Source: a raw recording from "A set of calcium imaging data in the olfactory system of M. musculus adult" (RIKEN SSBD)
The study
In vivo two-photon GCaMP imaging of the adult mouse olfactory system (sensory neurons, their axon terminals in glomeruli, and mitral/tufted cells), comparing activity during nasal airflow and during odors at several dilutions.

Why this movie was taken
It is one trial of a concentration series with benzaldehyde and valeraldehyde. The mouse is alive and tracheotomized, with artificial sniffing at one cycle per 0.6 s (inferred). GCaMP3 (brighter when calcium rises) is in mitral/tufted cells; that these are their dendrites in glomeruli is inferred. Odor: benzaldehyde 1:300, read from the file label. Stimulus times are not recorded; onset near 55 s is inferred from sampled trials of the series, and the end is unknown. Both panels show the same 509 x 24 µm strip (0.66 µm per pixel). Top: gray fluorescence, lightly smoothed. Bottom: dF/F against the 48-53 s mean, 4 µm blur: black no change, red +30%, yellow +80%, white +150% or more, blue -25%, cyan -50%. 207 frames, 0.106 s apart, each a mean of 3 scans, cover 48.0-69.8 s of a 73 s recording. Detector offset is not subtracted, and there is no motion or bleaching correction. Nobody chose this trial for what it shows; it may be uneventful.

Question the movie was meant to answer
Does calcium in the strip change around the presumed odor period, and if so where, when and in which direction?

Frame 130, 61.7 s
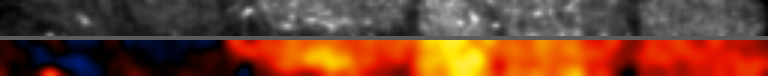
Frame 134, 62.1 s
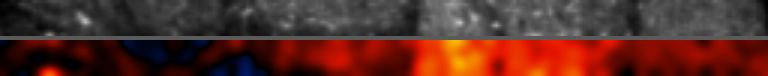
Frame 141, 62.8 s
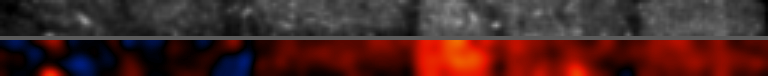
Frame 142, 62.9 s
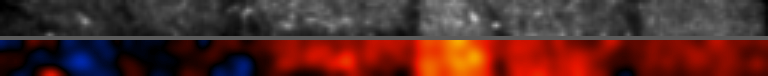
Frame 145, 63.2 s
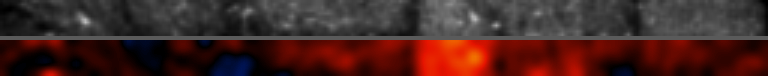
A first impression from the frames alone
When the drive collapses, the middle patch changes its sniff phase while the neighbour keeps its own. The noted crests of the middle patch run every 0.6 s to 61.0 s, then a weak one at about 61.4 s, then 62.4, 63.0 and 63.6 s. Extending the neighbour's crests (58.2, 58.8 s) by 0.6 s steps lands on 62.4 s, so the neighbour keeps its phase and the middle patch falls back by roughly 0.2 s to join it. Established knowledge: odor concentration can change response latency within the sniff. Inference: falling concentration delays the middle patch's firing while the neighbour may already be at the late limit, so the lead would encode strength of drive. Another possibility is that a late airflow-linked input takes over when odor drive ends.

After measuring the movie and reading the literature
A smell patch re-times when odor stops
In a mouse's smell center, one patch of nerve endings pulses early in each artificial sniff while an odor is on; once the odor response ends its pulses come about a quarter of a second later, close to its neighbors' timing, in five of five trials (one of them weak) from one animal.

The cause cannot be tested here: airflow, odor times, clean-air trials, raw scans and a second mouse are all missing. What can be tested is timing, and it holds.

During benzaldehyde, neighbouring patches of mitral/tufted dendrites (identity inferred) pulse once per 0.6 s artificial sniff, each at its own time. The middle patch crests at 0.354 s of the cycle before offset and 0.638 s after; its neighbour moves only from 0.531 to 0.593 s. The middle patch's jump is 0.25-0.30 s for any plausible sniff period. It survives detrending and differentiation, is uniform across the patch, and is not produced by a constant-phase source, by averaging three scans, or by image motion. Whether it is a delay or an advance round the cycle is undecided.

The patch becomes later in four of four other movies, one of them weak. The neighbour also becomes somewhat later in all four, by 0.02-0.15 s, so 'keeps its own phase' is approximate.

Does the lead encode strength of drive? Partly. Evidence for: phase slips from 0.058 to 0.204 s across the dilutions, mean signal falls at every offset, and rhythm amplitude falls with the shift in three of five trials. Evidence against: with the same odor at similar level, the patch is late after 1:100 (0.383 s; amplitude 0.200, mean dF/F 0.36) but early during 1:900 (0.111 s; 0.162, 0.43). With valeraldehyde its amplitude rises while its phase goes later. Its first weak crests at onset are already near the early time.

The reader's second idea, a late input taking over, fits better. After offset, 15 of 17 rhythmic patch-trials crest at 0.298-0.367 s of a fitted clock; some patches reach it by moving earlier. The middle patch returns to within 0.033 s of its pre-odor phase in five of five trials, but only one of those pre-odor rhythms is clearly above possible motion. The neighbour does not return to its pre-odor phase. The patch most rhythmic at 1:2700 nearly stops at offset while another persists, which argues against a fading copy of the odor response. I infer a change of source, about 55% likely; airflow drive, circuit after-effect and lingering odor remain open.

The nearest paper opened, PMC7378796, shows putative mitral cells advancing from their baseline phase during odor, graded with rate. What is left is the switch at offset, its shared late phase and the level-matched exception, in one mouse and one strip. Iwata et al. 2017, the likely source, could not be read and may show this.

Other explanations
1. Falling drive delays firing, so lead encodes drive (about 20% as main cause). For: M's odor-period phase runs 0.058, 0.058, 0.111, 0.204 s from 1:100 to 1:2700; drive falls at offset; latency and concentration are linked in print. Against: the level-matched 1:100/1:900 pair, early onset crests, shared endpoint, patches that jump earlier.
2. Residual odor clearing late from nose or tubing (about 20%). For: PMC6597857 attributes small post-odor transients to incomplete clearance. Against: patch A at 1:2700 nearly stops; N's post-odor rhythm at 1:300 does not decay over 7 s (0.199 to 0.229). Adaptation or inhibition of A could rescue it.
3. Indicator nonlinearity, averaging or detrending (about 3%). Against; M is late at mean dF/F 0.89 after valeraldehyde but early at 0.43 during 1:900.
4. Motion or spill-over (about 2%) for the post-odor rhythm. Against: checks, and the 1:100 trial. Motion remains possible for M's weak pre-odor rhythm in 4 of 5 trials.

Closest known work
Nearest opened: PMC7378796 (passages read). Putative mitral cells fire earlier in the sniff during excitatory odor responses than at baseline (207 vs 269 ms), graded with evoked rate; tufted cells barely shift. Same: odor moves output early from a later no-odor phase. Differs: spikes of single cells, odor against pre-odor; in the passages read, no offset, no convergence of glomeruli, no level-matched comparison. Left as new: the return at offset, its shared late phase, and the level-matched exception.
PMC13066794 (passages read): mouse glomerular OFF responses are inverted relative to ON and persist. Differs: no sniff phase in the passages read.
PMC6597857 (passages read): artificial inhalation; residual post-odor transients and rare clean-air responses. No offset phase change in the passages.
PMC6306510 (passages read): concentration increase shortens latency. No offset analysis in the passages.
PMC13116878 (passages read): airflow contributes to basal glomerular activity; describes Iwata 2017.
PMC6030445 (passages read): nothing on phase at offset.
Iwata 2017 Neuron: not available, not opened.

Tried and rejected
Motion, detrending and derivative, constant-phase simulation, three-scan averaging and spill-over as causes of the jump. A fixed 0.600 s clock, used at first, drifts by several hundredths of a second between baseline and post-odor; replaced by a fitted clock. The idea that all patches become later: rejected, N and F jump earlier in some trials. Return of every patch to its pre-odor phase: rejected for B. Delay against advance of M: undecided.

